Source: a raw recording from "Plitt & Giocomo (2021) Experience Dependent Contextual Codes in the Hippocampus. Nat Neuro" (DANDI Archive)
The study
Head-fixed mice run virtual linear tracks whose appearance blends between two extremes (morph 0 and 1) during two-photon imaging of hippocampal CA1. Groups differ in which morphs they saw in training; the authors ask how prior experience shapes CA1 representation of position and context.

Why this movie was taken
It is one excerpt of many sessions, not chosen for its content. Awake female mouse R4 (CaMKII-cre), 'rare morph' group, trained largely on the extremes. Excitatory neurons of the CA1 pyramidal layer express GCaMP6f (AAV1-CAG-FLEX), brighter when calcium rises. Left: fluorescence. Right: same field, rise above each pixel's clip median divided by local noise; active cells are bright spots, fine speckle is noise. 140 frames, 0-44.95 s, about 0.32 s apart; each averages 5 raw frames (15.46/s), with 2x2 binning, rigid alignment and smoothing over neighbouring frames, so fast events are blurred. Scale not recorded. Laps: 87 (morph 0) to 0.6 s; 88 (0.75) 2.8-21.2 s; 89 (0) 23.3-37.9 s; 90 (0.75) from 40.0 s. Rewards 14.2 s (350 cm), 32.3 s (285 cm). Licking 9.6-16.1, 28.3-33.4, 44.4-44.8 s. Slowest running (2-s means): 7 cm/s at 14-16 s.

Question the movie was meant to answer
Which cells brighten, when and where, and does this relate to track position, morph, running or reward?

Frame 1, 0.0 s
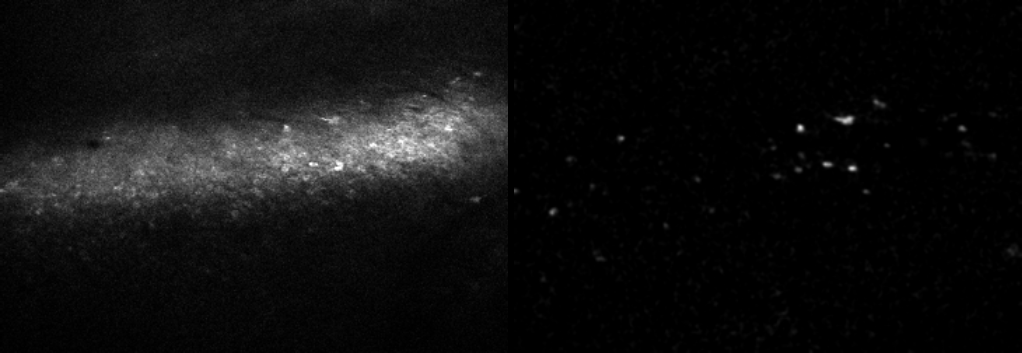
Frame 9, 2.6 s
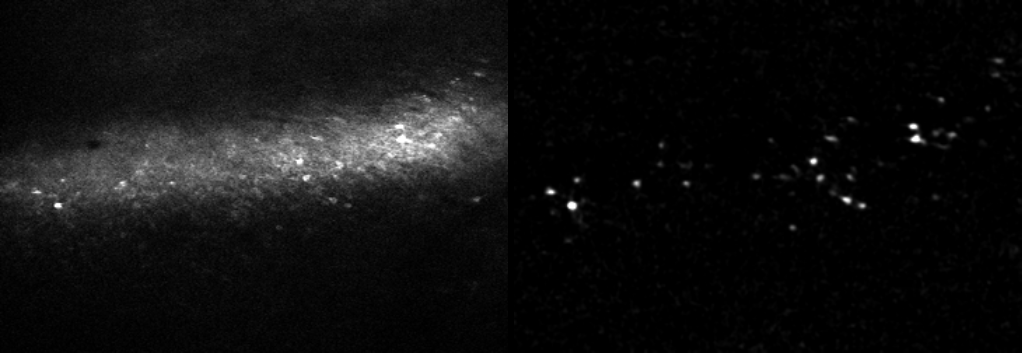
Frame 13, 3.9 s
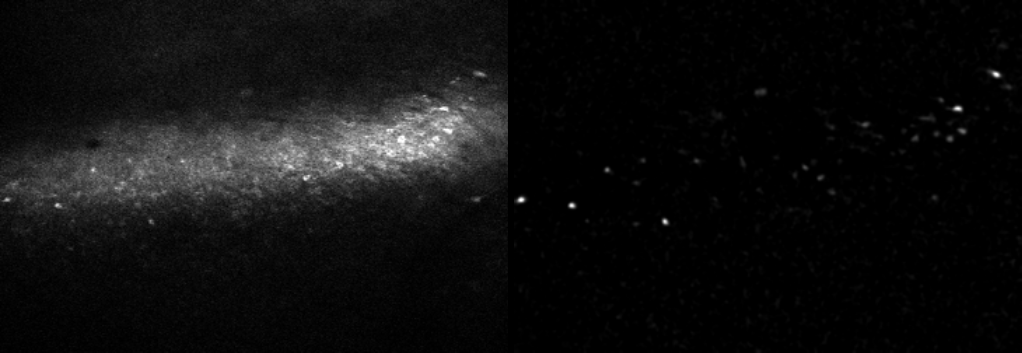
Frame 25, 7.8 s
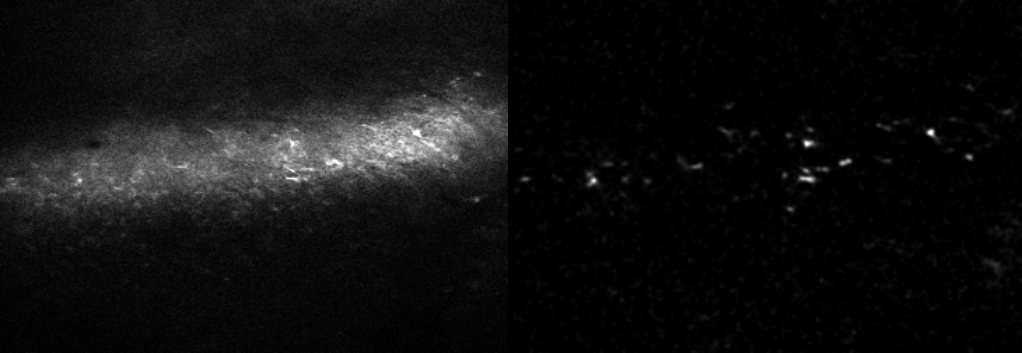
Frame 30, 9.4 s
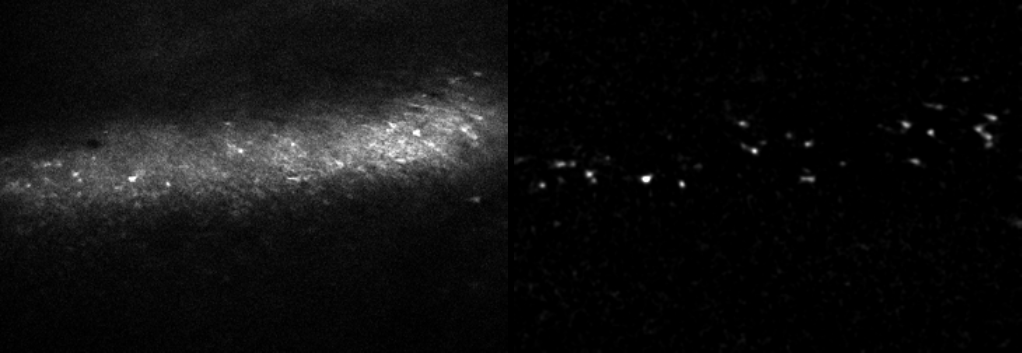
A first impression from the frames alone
The between-lap gap carries a context-dependent ensemble that may be memory or prediction. Seen: the gaps after laps 87 and 89 (both morph 0) light several of the same sites in the same order, including the low dim-end cell, the curved bright-stretch source and a lower-edge pair. The gap after lap 88 (morph 0.75) uses other sites. Inference: if the gap looks the same every time, CA1 is holding the context just left (hysteresis) or anticipating the next. Both matching gaps run from morph 0 to 0.75, so the clip cannot separate these. The background does not say what the mouse sees in the gap, so leftover visual differences remain possible.

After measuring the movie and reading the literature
Cell sequence recurs in matching gaps between laps
In one mouse, nearly the same sequence of hippocampal cells lit up in both gaps that led from one virtual track to the other and mostly different cells in the one gap going the opposite way, but it is untested whether this is memory, prediction or what was on the screen.

First, what is untested: what the mouse saw in the gap, and whether memory or prediction drives it. The source paper could not be opened, the record is silent, and no clip has enough gaps to cross previous with next morph.

What is seen is clear but narrow. In the main clip, one of three gap pairs matches. The two gaps from morph 0 to 0.75 correlate at 0.85; each correlates with the opposite gap at about zero, and the raw panel agrees. Eleven sites are shared where 1.6 are expected, in the same order (rho 0.91), including the sites the first reader named. The match survives merging sites that may be one cell (0.83) and dropping the ten strongest (0.55). Choosing sites only from frames outside the matching gaps reduces the contrast to 0.66 against 0.26 and 0.12, so "other sites" is an overstatement. Only 6 of 18 sites newly lit in the first gap return in the third, though all 5 newly lit in the third were active in the first.

Leftover calcium does not explain it all: the late half correlates at 0.71 and rises alone at 0.67. Yet the match begins before the lap ends and continues into the next lap, so the gap is part of a longer sequence. Averaging blurs timing and lengthens spill-over, but cannot link gaps 37 s apart.

Elsewhere the evidence is mixed. R2 repeats it: 1 of 1 testable movie, 0.78. Of three pairs sharing only the previous nominal morph, one matches weakly (R5, 0.27, within its permutation range) and two do not (F3 0.07, F5 -0.02). In R5, two gaps leading to the same morph do not match (0.00) although the laps then do (0.26), against pure prediction, but the earlier lap is unknown. One F5 pair matches at 0.61 with no nominal neighbour in common. It follows lap ends that resemble each other (0.28), but also precedes similar starts (0.33). F5 laps 32 and 33 have end frames alike up to 0.48 without matching gaps. R2's opposite gaps share a stretch up to 0.54. In F3 an unrelated pair exceeds its permutation range (0.16).

I lean to continuation of the map just left (0.45), ahead of scenery, instability and prediction. Of the papers I opened, Sun et al. is nearest: gap activity links trials there too, but track beginnings and ends stay alike between trial types. The order-dependent gap in this mouse is the only part left as new; splitter coding is its known kind.

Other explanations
1. Different scenery in the gap (end of the old track or sight of the next): about 0.25, could be higher. For: 12 ordinary gaps span 75-116 cm by 2-s speeds, as a corridor would; three others (R5 147 and 284 cm, R2's gap after unrewarded lap 38, 550 cm) and R4b (365 cm) do not. Against: a later task from the laboratory used a grey tunnel, which is not this task. Untested.
2. Prediction of the next lap: about 0.1. For: main and R2 pairs share the next morph; F5's matching gaps precede similar starts (0.33). Against: R5's same-next pair 0.00; F5's matching gaps lead to nominal 0.75 and 0.
3. Map switching or instability unrelated to context: about 0.2. For: F5 and F3 do not follow nominal morph; three gaps only in the main clip.
4. Calcium carry-over alone: not sufficient (late half 0.71, rises 0.67), but contributes early in the gap.
5. Artefact of motion, drift, averaging or display: below 0.03. Five-frame averaging and 1-2-1 smoothing spread signal over about a second and blur order, so raise neighbouring-frame and lap-end spill; they cannot link gaps 37 s apart. Median subtraction was checked on the left panel, and site choice was checked and does inflate the contrast. Excerpting to 45 s leaves only three gaps and could make a chance pairing look like a rule.

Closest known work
Nearest opened: PMC11964937 (Sun et al. 2025; passages read). CA1 imaging, two interleaved virtual tracks, 2-s dark teleportation. Same: gap activity links one trial's end to the next start; trial-type-specific ensembles under identical cues. Differs: there the track's beginning and end stay correlated between trial types; here the gap differs between the two orders in the main clip (0.03, or 0.26 with stricter site choice). What is left as new is only that contrast, in one mouse and untested for scenery.
PMC12229899 (Sosa, Plitt, Giocomo 2025; passages read): same laboratory, activity through a grey teleport zone; reward-relative sequences extend sparsely into it. Differs: no sorting by previous or next context in the passages read.
PMC9829411 (splitter-signal review; passages read): retrospective and prospective coding on shared path segments. Differs: mazes, not a gap between virtual contexts.
PMC7229120 (splitter neurons; listing only) and PMC5575492 (flickering model after an abrupt switch; listing only), not opened: related leads.

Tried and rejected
Carry-over alone, rejected. Motion or drift, rejected: B at similar speed does not match, and the most distant gaps do. One bright cell or split cells driving the match, rejected: 0.55 after dropping ten sites, 0.83 after merging. Rule by nominal previous morph: not supported, 1 weak of 3 pairs. Strict next-lap rule: disfavoured but not excluded. Wholly context-specific gap: not supported; R2 shares a stretch up to 0.54, and main A-B is 0.26 with sites chosen outside A and C. F3 gaps .5>0 and 0>.75 share no neighbour yet correlate at 0.16, above that movie's permutation maximum 0.11, which also goes against context specificity. The 95th percentiles in a check were not used because they include windows next to the true match.

